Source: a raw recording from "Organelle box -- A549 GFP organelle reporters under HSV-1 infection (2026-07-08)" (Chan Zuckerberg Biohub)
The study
Live human lung adenocarcinoma A549 cells, each well carrying one GFP-tagged organelle marker, were left uninfected or infected with mCherry-tagged herpes simplex virus 1 (HSV-1) at MOI 3 and imaged on a spinning-disk confocal. The collection allows organelles and nuclei to be compared with and without infection.

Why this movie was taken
It is one of 18 uninfected control fields for this marker (wells A4 and D4; this one is A4), alongside 32 infected fields. Nobody selected it for an event. Top left: GFP-PEX3, marking peroxisomes (maximum projection, possibly not the cells' whole depth). Top right: label-free phase, one plane, reconstructed from brightfield. Bottom left: the channel for the virus's mCherry, one plane. Bottom right: Hoechst (DNA), one plane. There are 7 frames, at 0, 3, 6, 9, 12, 15 and 18 h after virus was added to the infected wells; 0.351 µm per pixel. Cells can move, divide or detach unseen between frames. Fluorescence is reduced in size, with gamma 0.7 and fixed contrast; the brightest parts can saturate. Bleaching, drift and focus are uncorrected.

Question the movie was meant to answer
Without infection, do peroxisome distribution and brightness, cell shape and number, nuclei, or the mCherry channel change over 18 h, and if so how?

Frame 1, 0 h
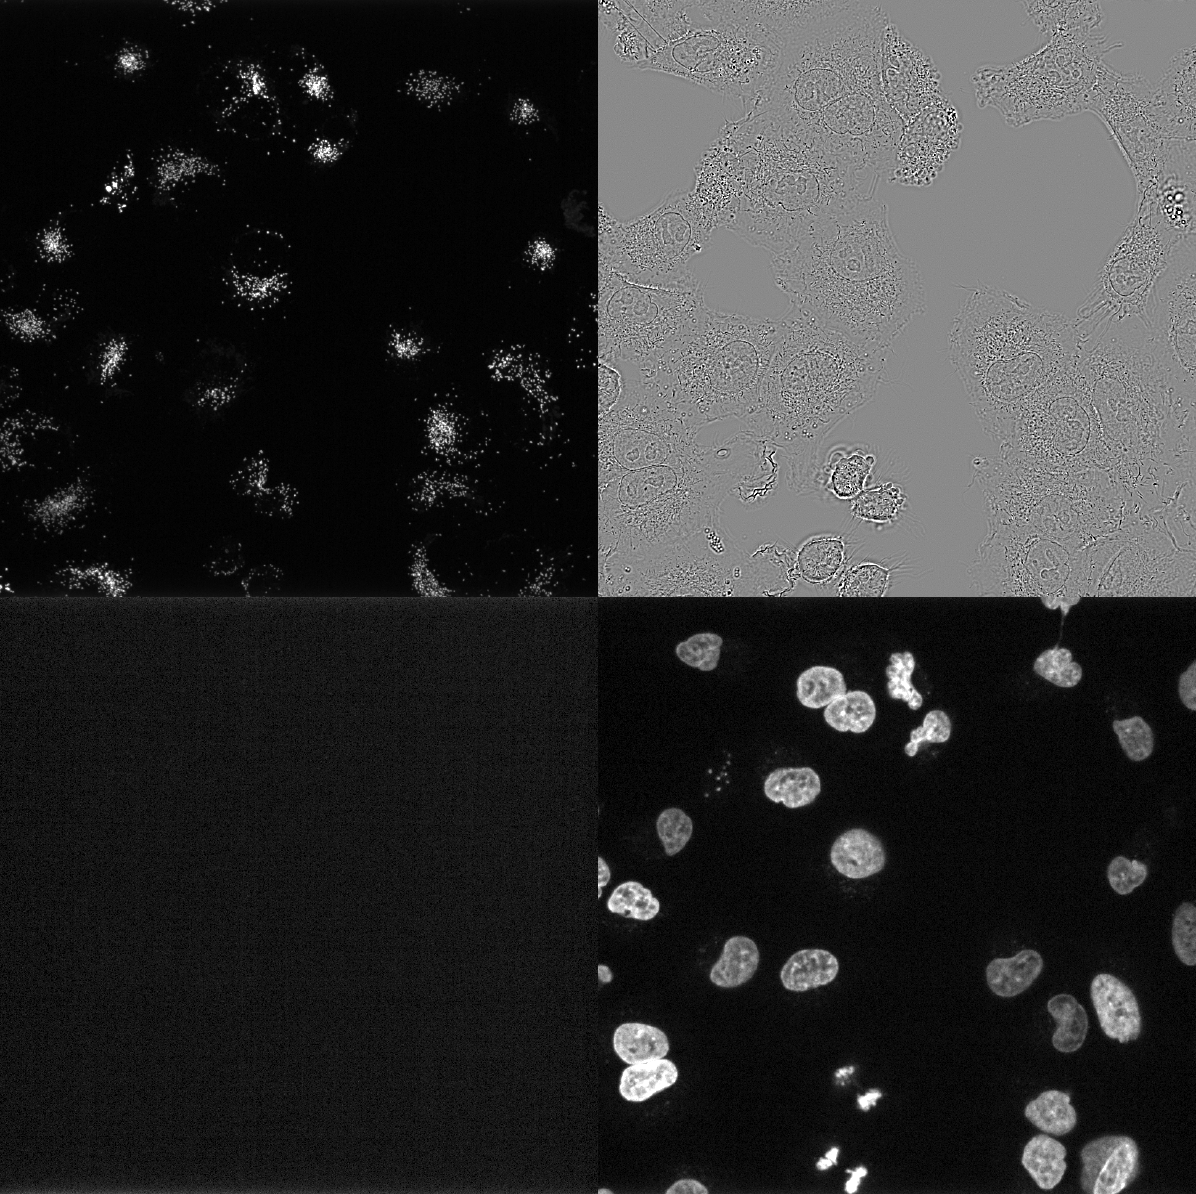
These are A549 lung carcinoma cells, spread in loose islands with open substrate between them. PEX3 sits in the peroxisomal membrane, where it receives other membrane proteins from PEX19, so the GFP tag outlines organelles that oxidise very long-chain fatty acids, handle hydrogen peroxide and support antiviral signalling. In mammalian cells peroxisomes travel on microtubules and multiply by growth and fission. This uninfected well shows what they do without HSV-1, giving the baseline for virus-driven change.

The peroxisomes are discrete puncta, mostly gathered beside the nucleus, probably around the microtubule-organising centre. Some cells hold them compactly, others scatter them outward, so the cells already vary widely before any time has passed.

The population is cycling: two pairs of condensed chromatin masses lie in rounded neighbouring cells, fitting late mitosis, and in at least the upper pair both daughters carry peroxisomes. Abutting interphase nuclei could be recent sisters or binucleate cells. Two neighbouring cells have lobed, bright nuclei, and a DNA thread joins two nuclei at the field edge, probably a chromatin bridge from faulty segregation. Such irregularity is therefore not evidence of infection. The mCherry channel shows only background, as expected without virus.

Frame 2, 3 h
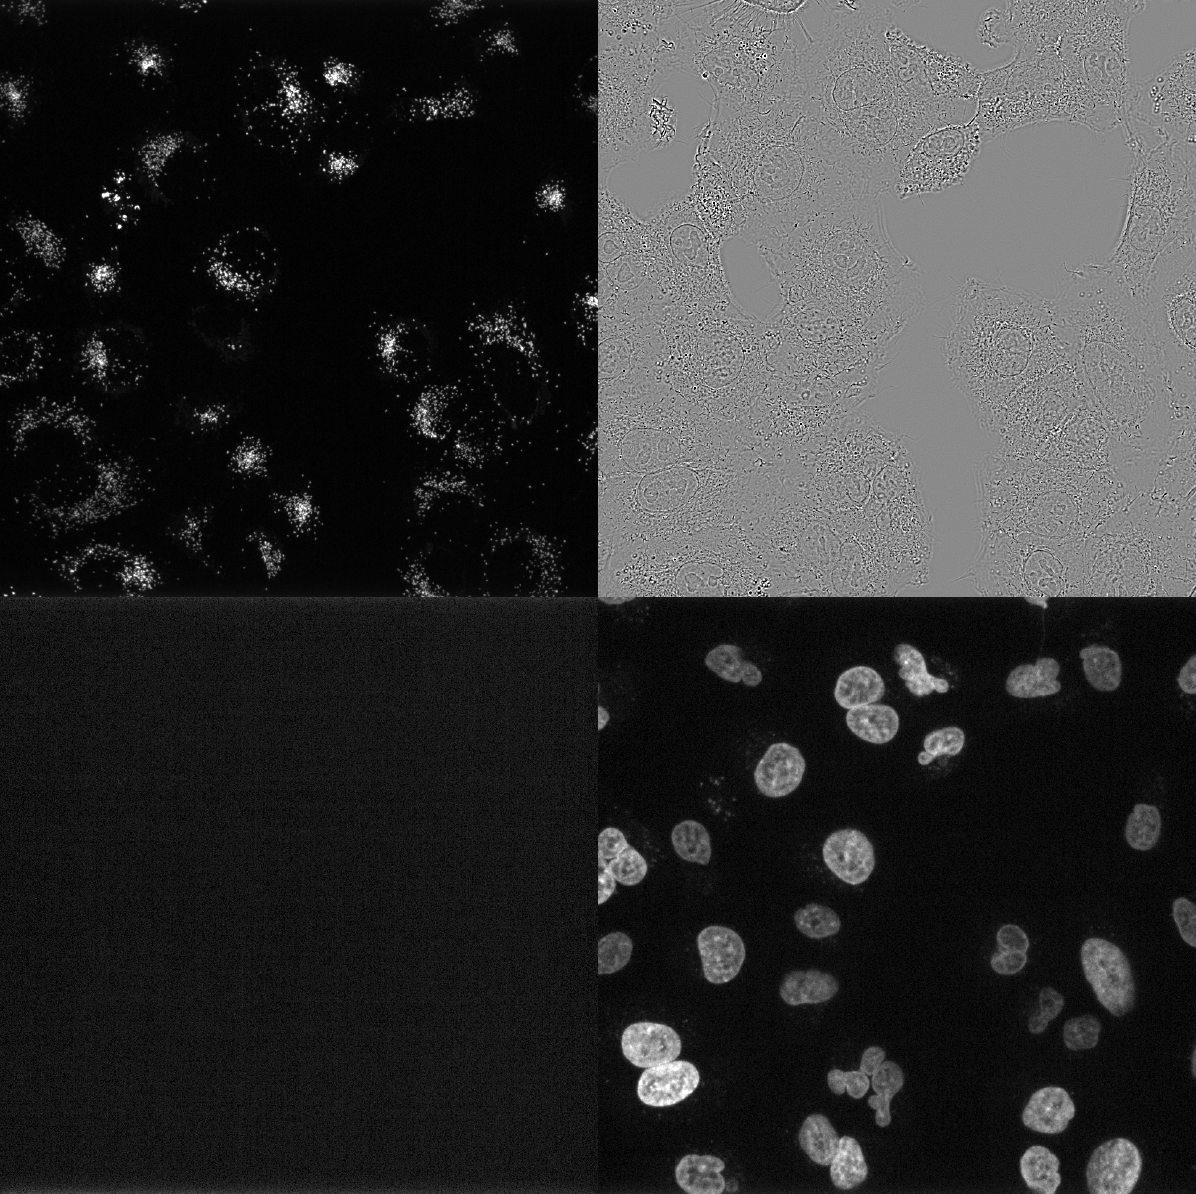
Both divisions completed, but only one produced normal nuclei. The daughters have reattached and spread across the gap. The lower pair rebuilt smooth, oval nuclei, whereas the upper pair has clusters of small nuclear lobes, probably because poorly segregated chromosomes were enclosed separately. Peroxisome clusters accompany both pairs, mostly on the outer sides of the nuclei, perhaps where each centrosome has organised its microtubules.

At least two more cells probably divided unseen. Two dimmer nuclei lie near where one stood in the central island, though one could have migrated in. Across the channel, a kidney-shaped nucleus has given way to two smaller, dimmer ones. A large peroxisome cluster lies beside one and only a sparse group beside the other, so peroxisomes need not be shared equally. The chromatin thread at the field edge has lasted 3 h.

The uppermost abutting nuclei remain together and share one main peroxisome cluster, favouring a binucleate cell over recent sisters. Other peroxisomes rearrange without a common direction, and mCherry stays at background.

One caution about PEX3: the coarse blobs in the narrow left cell overlie Hoechst-positive specks and no clear nucleus, so they may be autofluorescent lysosomes or debris.

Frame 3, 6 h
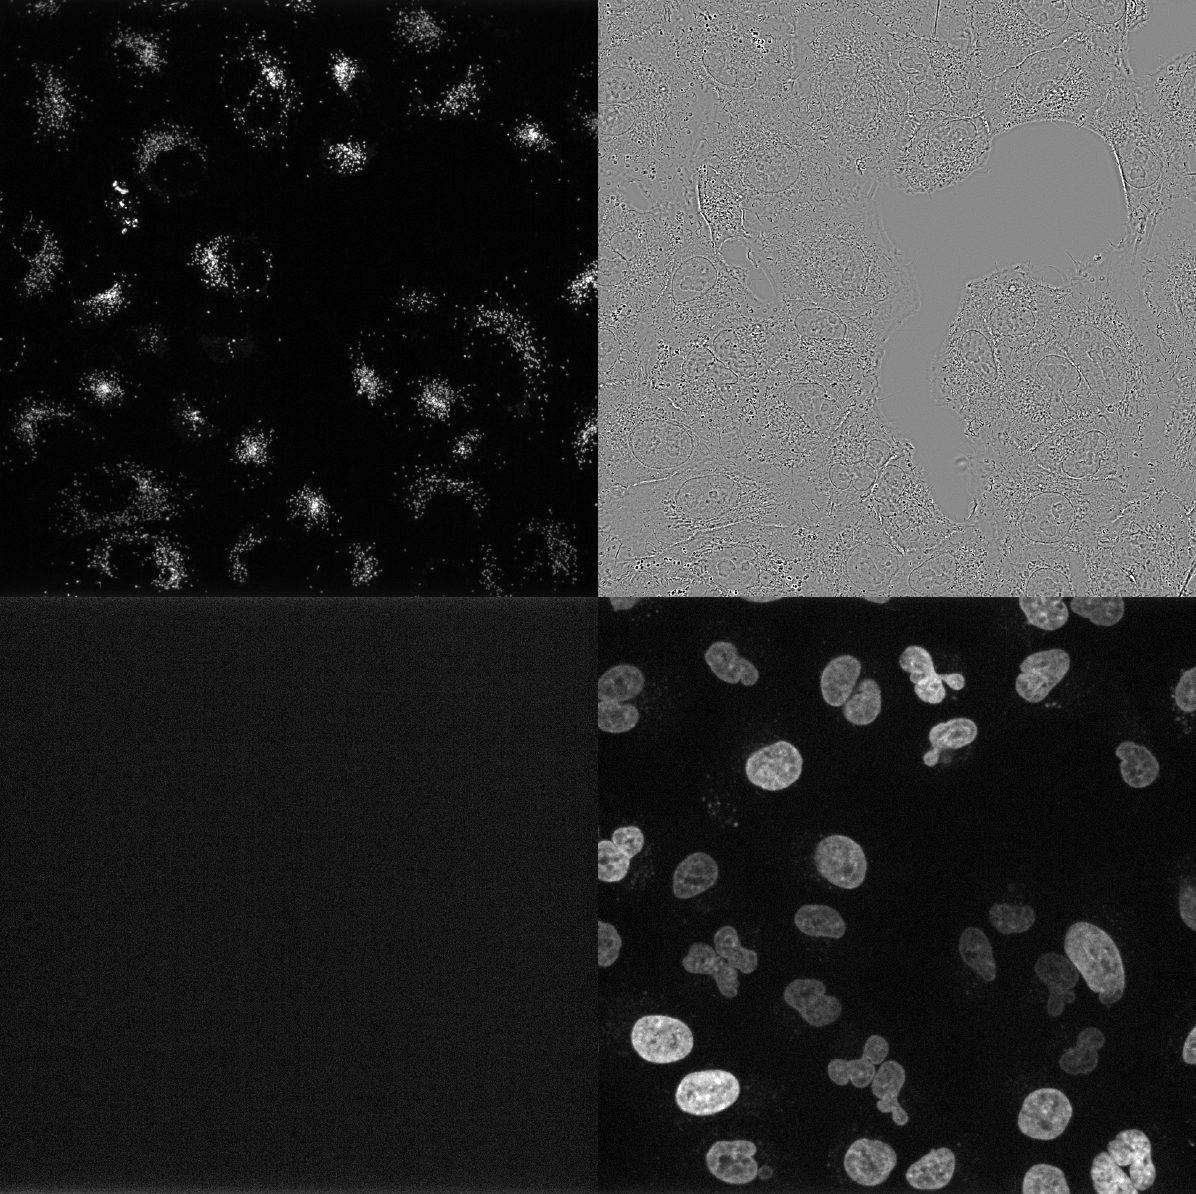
The cells kept cycling and spreading, with at least one more probable missegregation. In the lower left island, one large smooth nucleus is replaced by a dimmer cluster of about four lobes, with a compact PEX3 cluster on one side and a faint one opposite. This fits chromosomes enclosed separately after a faulty mitosis that fell between frames, though whether cytokinesis finished is unclear. In the island across the channel, two separate nuclei stand where one dim, two-lobed nucleus lay at 3 h, one with a dense peroxisome cluster and the other with a few scattered puncta. They divided since, or were overlapping daughters already. A second lobed cluster near the lower right corner holds about twice the Hoechst signal of its neighbour, fitting overlapping nuclei or one lobed nucleus.

Cells have spread into the open substrate, closing most of the left gap and the lower end of the central channel. The smooth-nucleus daughters of the 0 h division moved apart, and so did the two large nuclei at the lower left, so those were probably separate cells. The uppermost pair still shares its peroxisomes, supporting a binucleate cell.

The chromatin thread has faded to a short, faint trace; it may be thinning or leaving focus. Peroxisomes remain mostly juxtanuclear without a shared shift, and mCherry stays at background.

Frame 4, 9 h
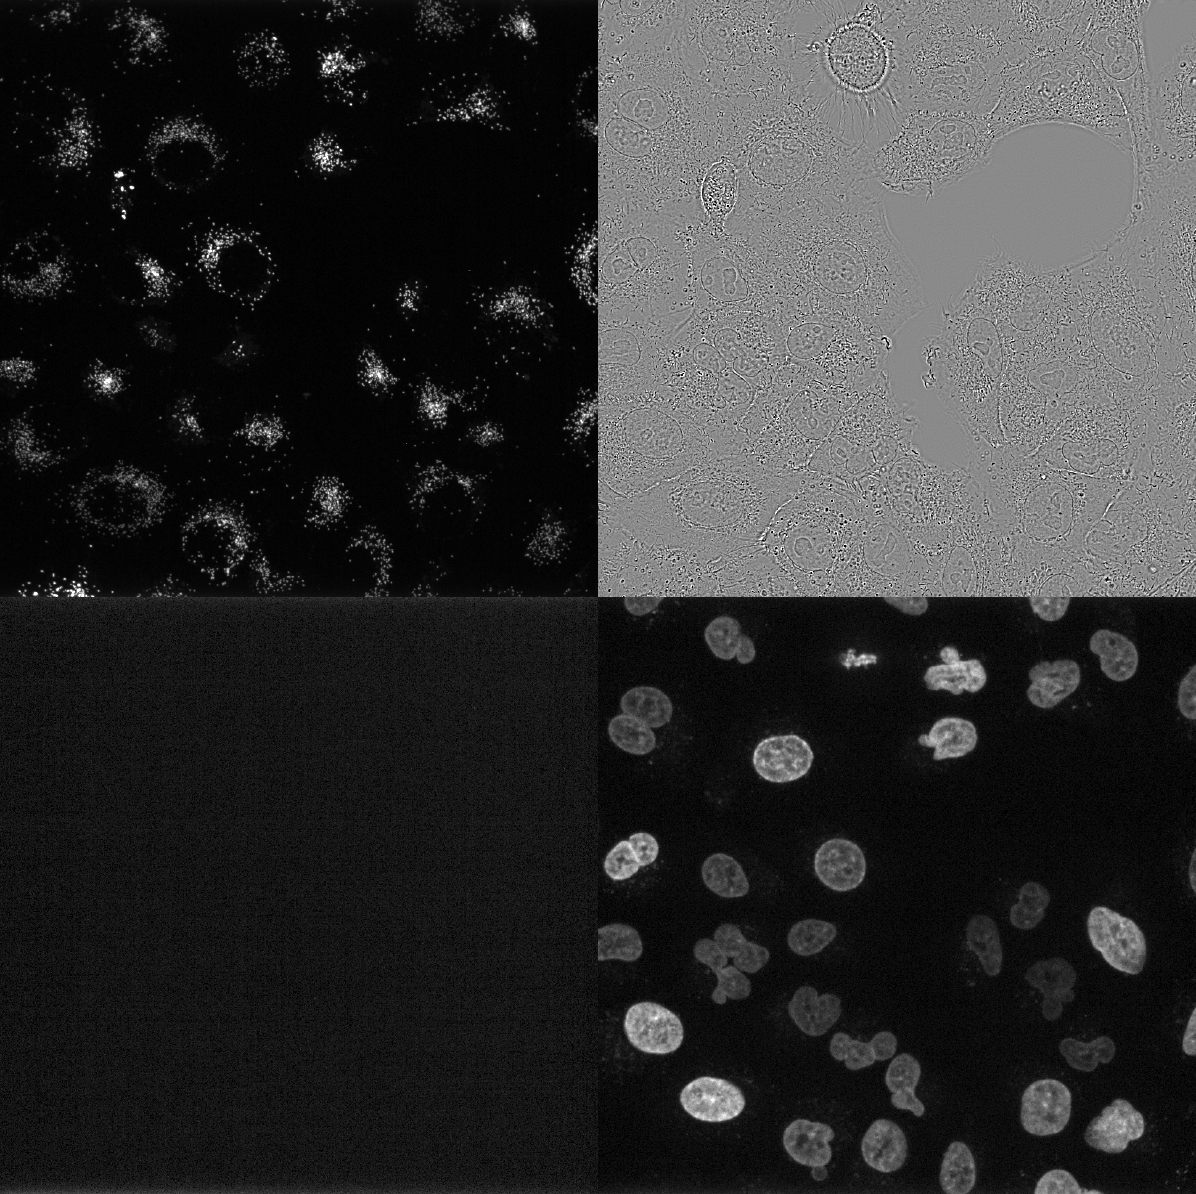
The binucleate cell near the top has entered mitosis. It has rounded up on fine retraction fibres, and its two nuclei are replaced by one irregular mass of condensed chromosomes. Both genomes therefore probably share one division, with a spindle that may be multipolar. The plate looks small, perhaps because a single plane cuts through a tall cell. The peroxisomes have left their juxtanuclear cluster and are scattered through the rounded cytoplasm. Probably the interphase microtubule array that gathered them has given way to the spindle, and scattering would help each daughter inherit some. Peroxisomes have been described clustered around spindle poles in mitosis (PMC6664238), but no polar clusters are evident here.

In interphase, several large, spread cells now carry peroxisomes in fuller rings around the nucleus, while others keep compact clusters, so there is still no population-wide shift. The lower-left lobed cluster persists. Near the lower right corner only one bumpy nucleus remains in view, with about half the cluster's Hoechst signal, favouring two overlapping nuclei, one of which has left the field.

The narrow left cell has become compact, with its coarse blobs still present. Cells narrow the central channel further, and mCherry stays at background.

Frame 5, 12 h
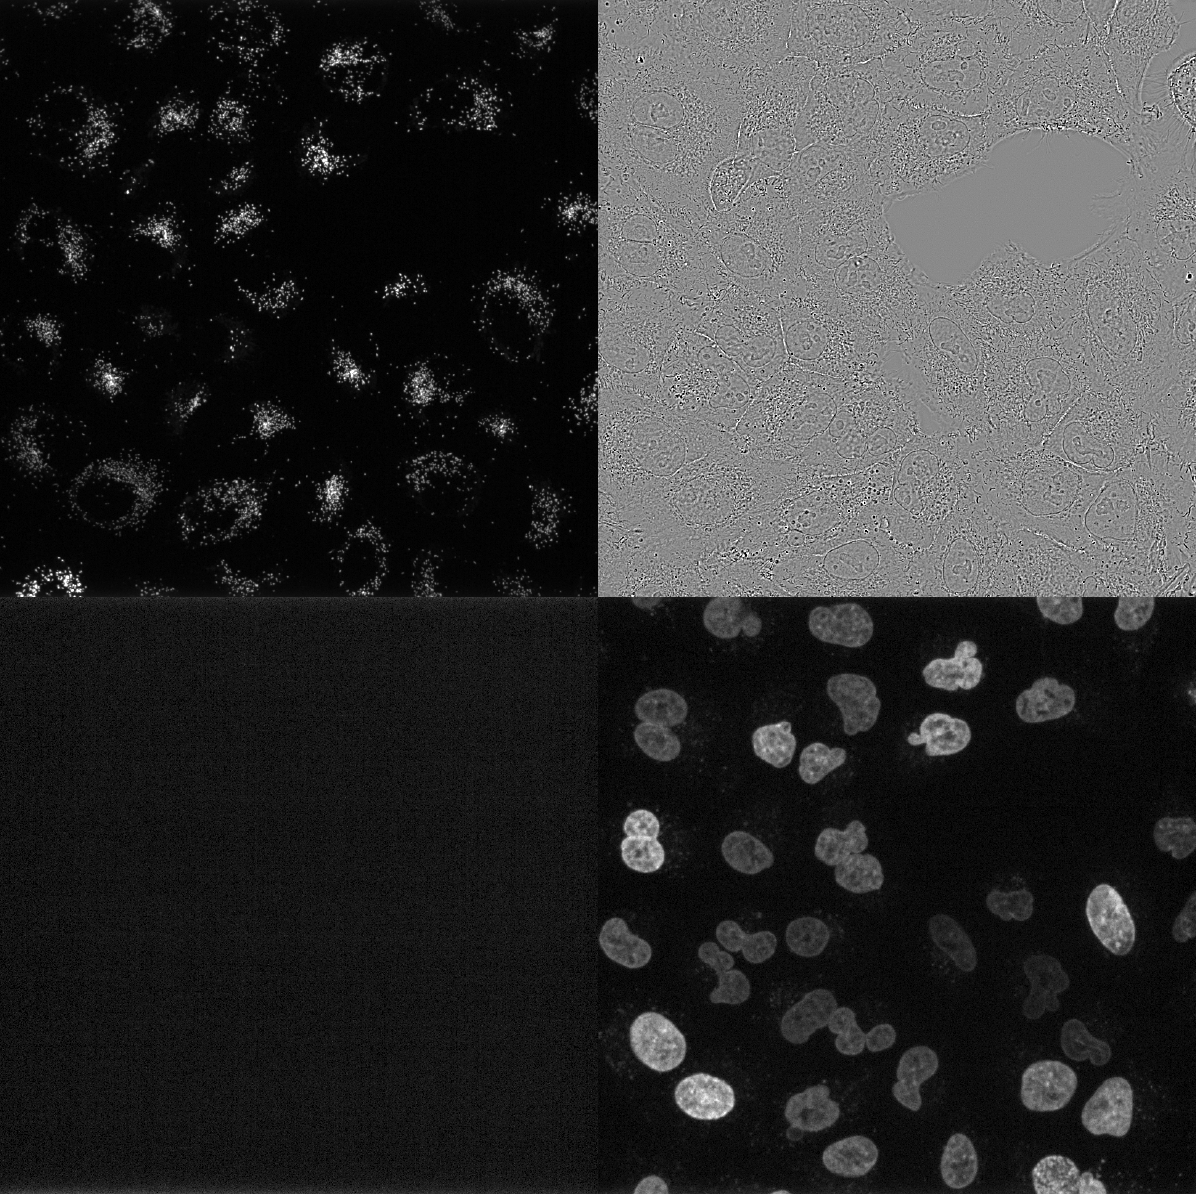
At least three cells divided in these 3 h, and peroxisomes followed their daughters. The binucleate cell's single chromosome mass gave way to two large nuclei, with peroxisomes around each. This favours a bipolar division that pooled both genomes, rather than the multipolar one I raised, though a plate seen in one plane cannot show every chromosome.

Two cells left of the gap also divided. One had a nearly complete peroxisome ring at 9 h, but the other only a cap around about half its nucleus, and other ringed cells have not divided. Both nuclei were among the largest in view, about 300 µm², so nuclear size probably marks G2 better than a ring does. In the central pair, peroxisomes gather on opposite outer sides of the abutting nuclei, probably around each daughter's centrosome, and several new nuclei are knobbed, suggesting imperfect segregation. The lower-left lobed cluster has separated into two lobed nuclear groups, one beside compact peroxisomes and one beside a faint group, which suggests that its cytokinesis did finish, with unequal inheritance.

Another cell has rounded up at the right edge, on retraction fibres and with scattered peroxisomes, probably in mitosis. The narrow left cell persists but has lost most of its coarse blobs, making them still less likely to be peroxisomes. Cells have pinched the central channel down to small remnants. mCherry remains at background.

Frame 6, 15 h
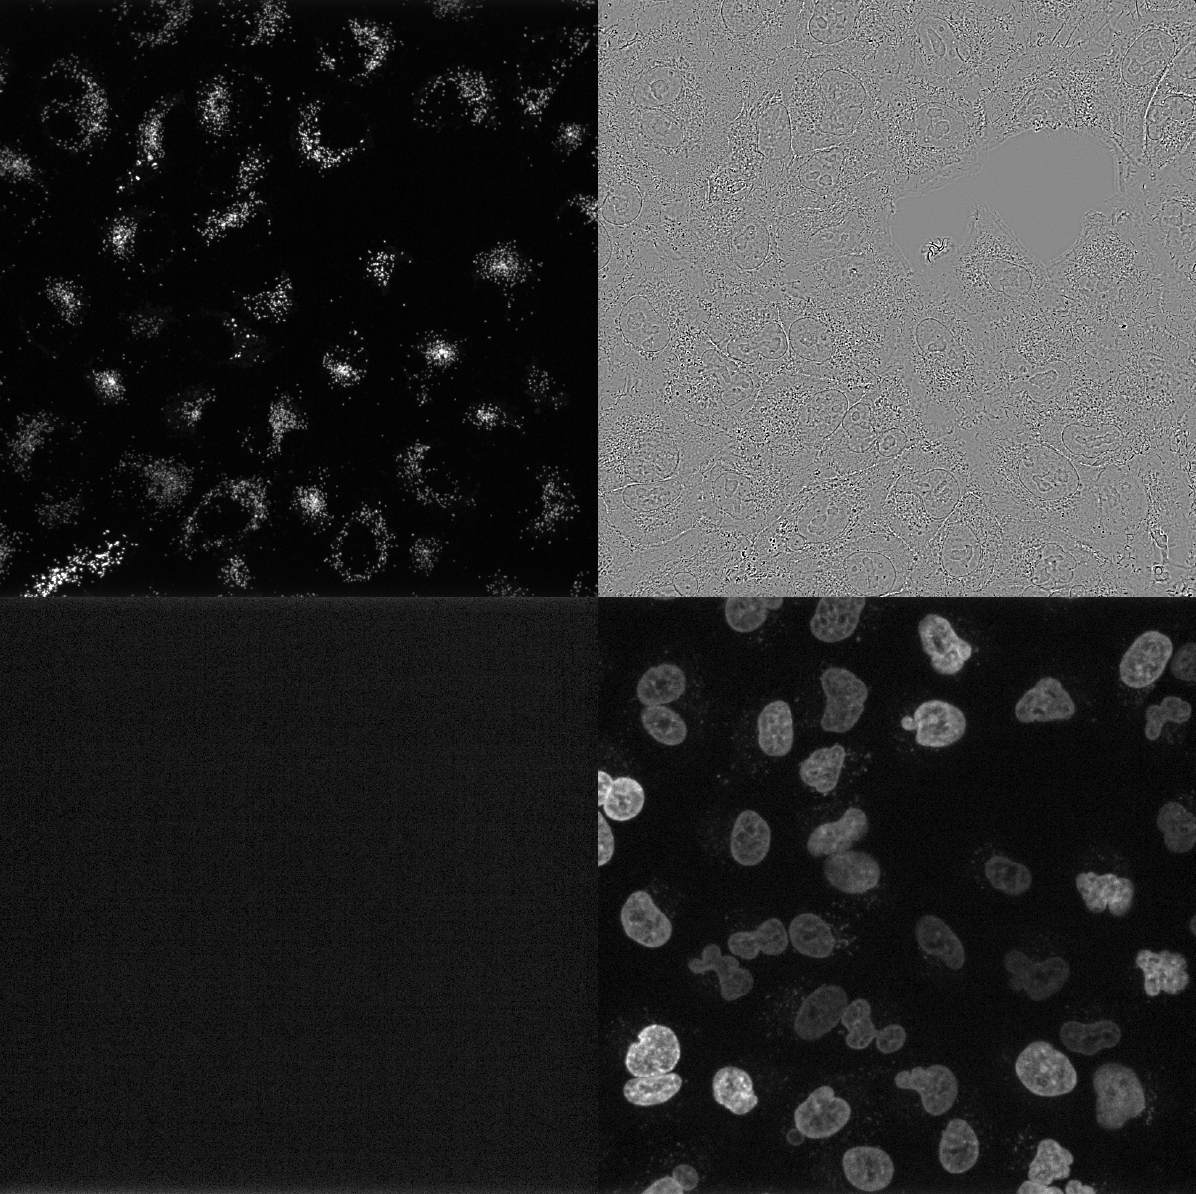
At least two more cells with large nuclei have probably divided. The bright oval nucleus beside the gap is replaced by two lumpy nuclei. The lower of the two large nuclei near the lower left corner is replaced by two smaller ones. Before dividing, the second had a nearly complete peroxisome ring but the first only a partial one, and ringed cells with smaller nuclei remain undivided. This links large nuclei with G2 more firmly than rings. In the first pair, one daughter's peroxisomes form a much brighter cluster, perhaps through unequal inheritance or different packing. In the second, clusters lie on outward-facing sides.

The cell that was rounded at the right edge has flattened and now holds a dim nucleus of several lobes cupping a compact peroxisome cluster, with another dim nucleus beside it, so its mitosis probably missegregated. Near the bottom edge, a large nucleus with speckled, possibly prophase chromatin at 12 h has given way to a smaller, lumpy one, probably a further division.

Several nuclei knobbed at 12 h are smoother, probably as envelopes expand and lobes merge, though one keeps a detached-looking bud. Strongly shaped nuclei are therefore partly a transient post-mitotic state.

The central channel has closed and cells extend wedges into the upper gap. The strikingly bright PEX3 at the lower left belongs to a cell that has been moving in from the edge since 9 h, so it does not show induction. mCherry stays at background.

